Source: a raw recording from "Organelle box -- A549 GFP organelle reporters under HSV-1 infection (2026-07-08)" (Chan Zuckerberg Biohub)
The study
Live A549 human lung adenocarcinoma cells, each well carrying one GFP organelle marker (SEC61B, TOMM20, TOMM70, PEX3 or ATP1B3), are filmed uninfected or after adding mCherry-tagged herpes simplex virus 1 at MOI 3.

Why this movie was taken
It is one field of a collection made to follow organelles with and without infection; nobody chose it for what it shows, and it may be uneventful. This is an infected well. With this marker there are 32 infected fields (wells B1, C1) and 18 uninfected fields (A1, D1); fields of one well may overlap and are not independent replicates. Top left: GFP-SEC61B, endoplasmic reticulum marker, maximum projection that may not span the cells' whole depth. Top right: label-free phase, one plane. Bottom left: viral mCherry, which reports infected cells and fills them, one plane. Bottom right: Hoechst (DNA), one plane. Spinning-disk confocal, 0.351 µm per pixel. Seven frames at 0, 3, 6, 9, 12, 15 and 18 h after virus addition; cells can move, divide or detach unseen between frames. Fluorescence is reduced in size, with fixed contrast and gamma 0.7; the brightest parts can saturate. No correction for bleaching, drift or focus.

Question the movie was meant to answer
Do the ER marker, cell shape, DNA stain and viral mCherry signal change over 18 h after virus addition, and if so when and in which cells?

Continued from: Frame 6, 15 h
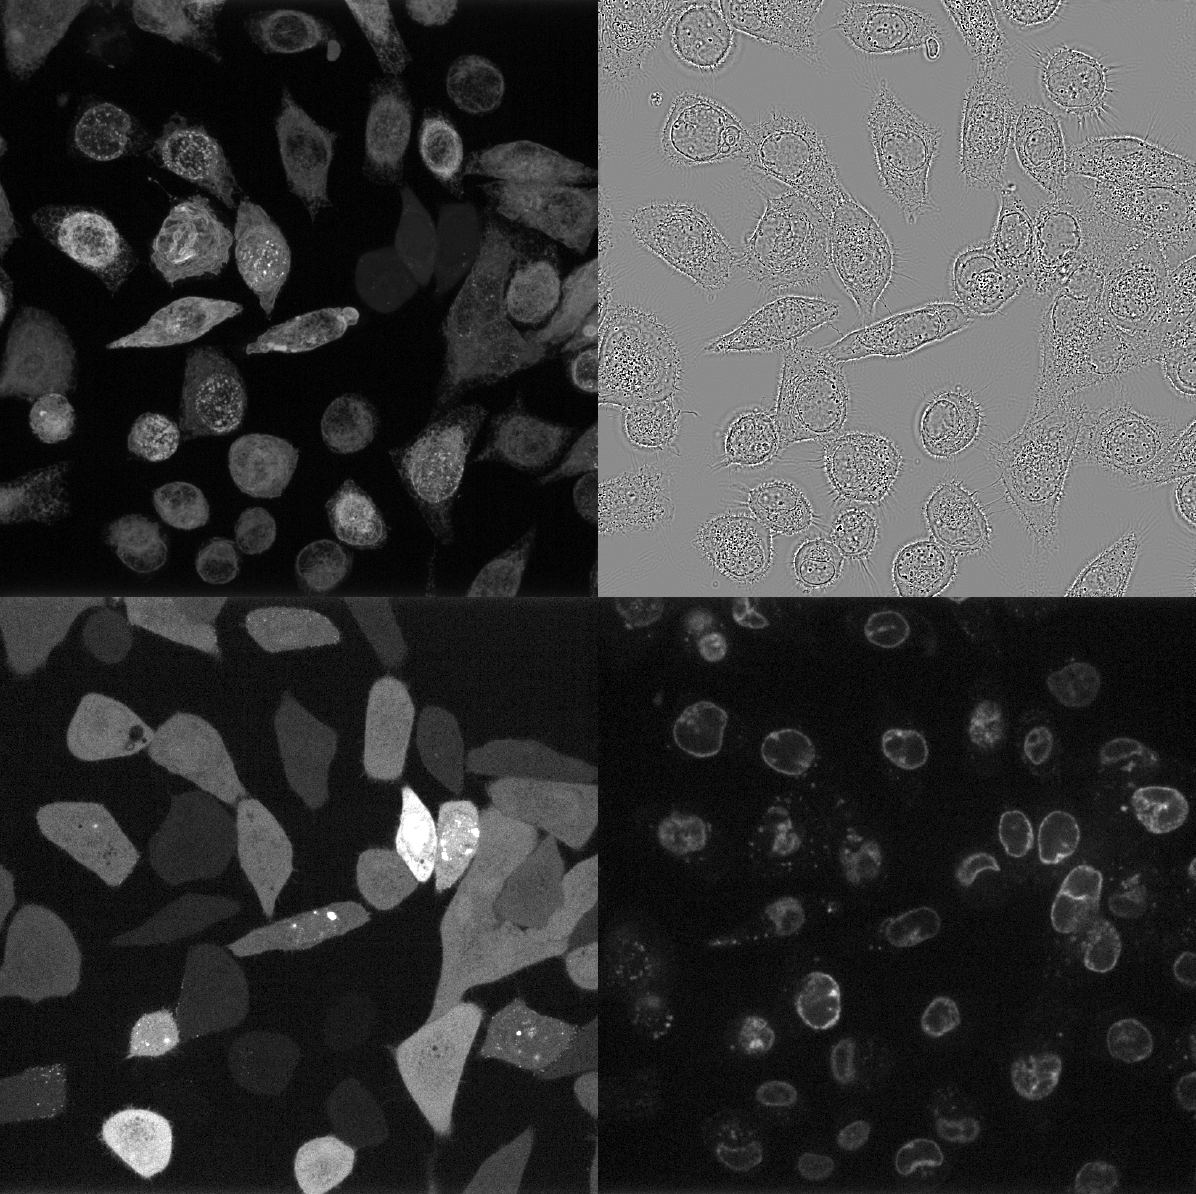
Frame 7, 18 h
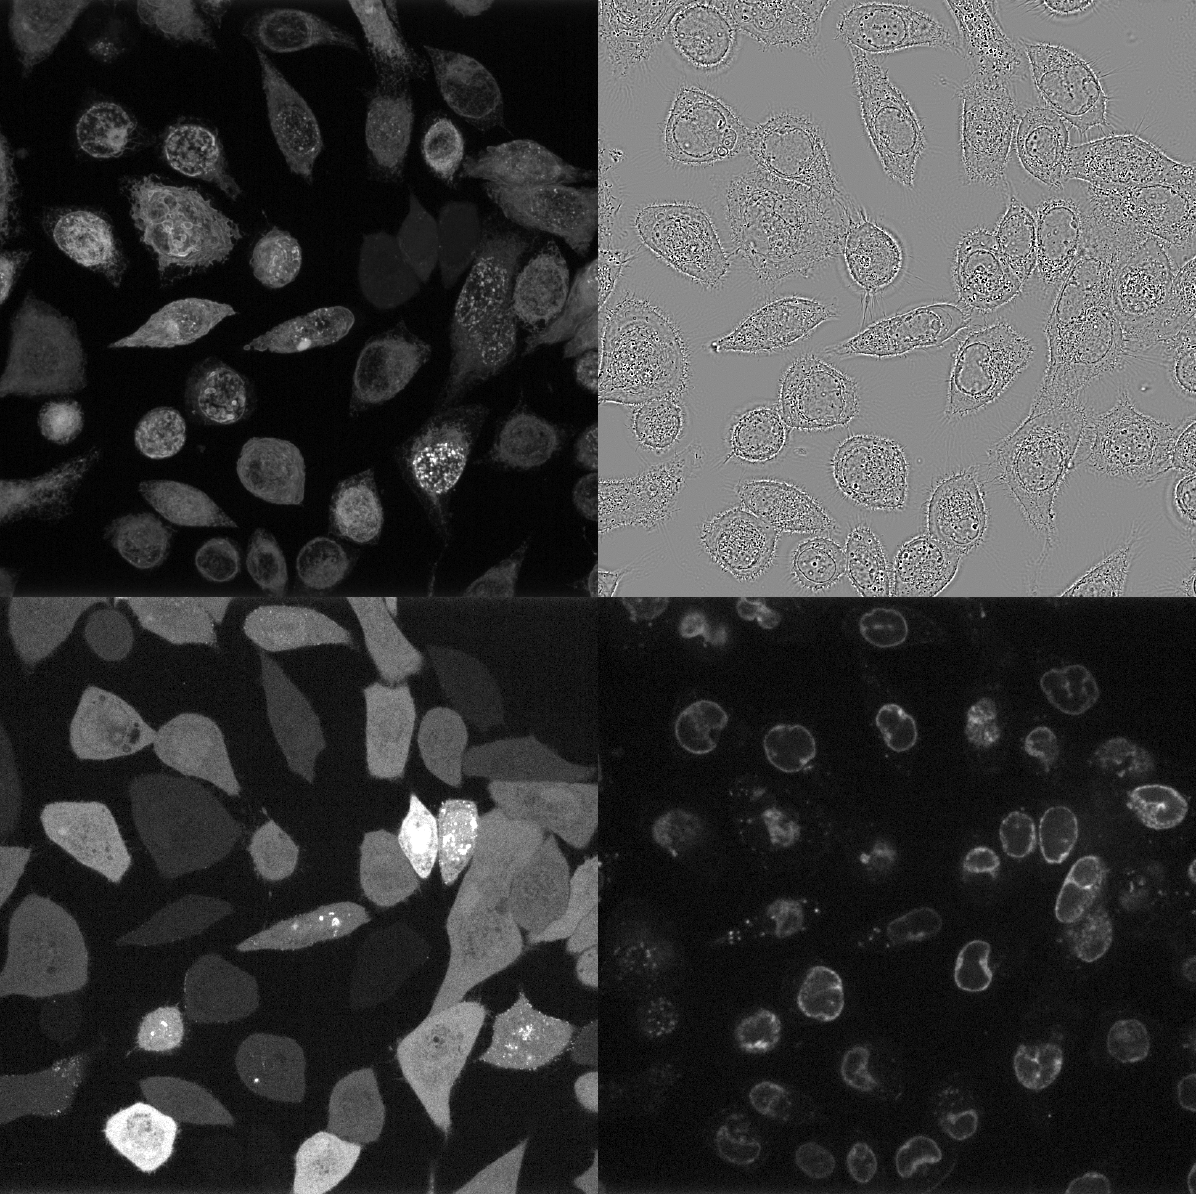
Shape recovery and late remodelling now go on side by side, often in the same cell. Several spheres have spread again: one right of centre is now a polygon with barely detectable mCherry and a deep chromatin crescent, a lower-cluster cell is a spindle that has gained mCherry, and the upper cell that rounded by 15 h has flattened, with faint mCherry and a Hoechst rim. This strengthens the idea of an early, reversible rounding phase. A second contraction comes later: two cells already positive, with SEC61B specks at 15 h, have rounded up. One has halved its projected area; its nuclear profile is smaller, with a bright band and a separate bright Hoechst clump beside it. Injury is possible, but specks lay next to this nucleus before.

SEC61B has gathered into intense specks over one nucleus at lower right, and new specks lie over both nuclei of the merged cell above it, hardly elsewhere in its cytoplasm. This placement favours folding of nuclear-envelope or adjoining ER membrane over new synthesis, though reporter aggregation is possible. The former presumed mitotic cell spreads further, with looped ER membranes and clumped Hoechst, still undivided.

The teardrop cell's nuclear profile is as large as at 12 h, which argues against nuclear collapse. Most cells remain attached at 18 h. Uninfected fields show no general rounding, chromatin clearing or nuclear SEC61B specks, so these changes belong to the virus-treated wells.

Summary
HSV-1 delivers its genome to the nucleus, replicates DNA there and uses the ER and nuclear envelope to make glycoproteins and export capsids (known from other work). At 0 h the A549 cells are mostly spread, with lacy ER and textured nuclei. By 6 h many have retracted and their ER has compacted, yet only two clearly show viral mCherry. Over a dozen express it by 9 h and most by 12–15 h, at very different levels. From 9 h, first in the earliest positives, chromatin moves into rims, then crescents and bars around cleared nuclear interiors. This is best explained by expanding replication compartments [PMC6832731], and by 15–18 h it affects about 60% of measurable nuclei. Several rounded cells re-spread between 9 and 18 h, while a few positive ones contract late, and one pair of neighbours probably fuses by 15 h. SEC61B stays present but gathers into specks over nuclei in a subset at 15–18 h. Most cells remain attached; no step of capsid assembly or exit is seen directly.

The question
Yes, all four readouts change, and the uninfected fields examined (one in each of two wells) do not follow. mCherry appears at 6 h and rises unevenly through 18 h; uninfected fields stay at background. Shape changes start earlier: one cell has rounded by 3 h and many have retracted by 6 h, largely before mCherry. Cell-covered area falls from 80% at 3 h to 61% at 6 h and 43% at 18 h; two other infected fields also contract, while uninfected cover keeps rising. ER compaction accompanies rounding. SEC61B specks over nuclei emerge at 15 h and intensify by 18 h in infected fields only. From 9 to 18 h the median projected SEC61B signal within cells falls by 27–37% in three infected fields and by 2–6% in the uninfected ones, though cell thickness affects this. Chromatin rims are clear from 9 h and widespread by 15 h, in strongly and weakly positive cells, against at most 8% of uninfected nuclei. Imaging stress is thus an unlikely cause of the early rounding; live infection and inoculum exposure are not separated. Hoechst also dims in uninfected fields, so I rely on its pattern.

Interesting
1. Rounding precedes detectable mCherry and often reverses (6–18 h). Incoming virus or early viral proteins may transiently alter adhesion or contractility. Confidence is high for the sequence and its restriction to virus-treated wells, low for the mechanism. Compare UV-inactivated virus and mock inoculum, with minute-scale imaging and a contractility inhibitor.

2. Nuclear remodelling and SEC61B specks do not scale with mCherry. One lower-cluster cell has a chromatin rim at 15 h before any detectable mCherry, the cell right of centre has a deep crescent at 18 h with barely any, and a cell at lower right has the most intense specks without the strongest mCherry. The reporter may not measure infection stage, and the specks may be folded ER or nuclear envelope. Confidence is high for the mismatch, low for speck identity. Stain ICP8, lamin and a second ER protein, and use correlative electron microscopy.

3. SEC61B-poor cells tend to express mCherry early. Two of three poor neighbours lead here, but the third lags; across cells at 9 h, GFP and mCherry correlate weakly and inversely in this field and another of the same well (rank correlation about −0.4), without significance in a sparser field of the second well. Reporter-poor cells may permit faster viral expression, or share a cell-cycle state or lineage. Confidence is low. Correlate 0 h GFP with mCherry onset across all infected fields, then infect GFP-sorted cells.

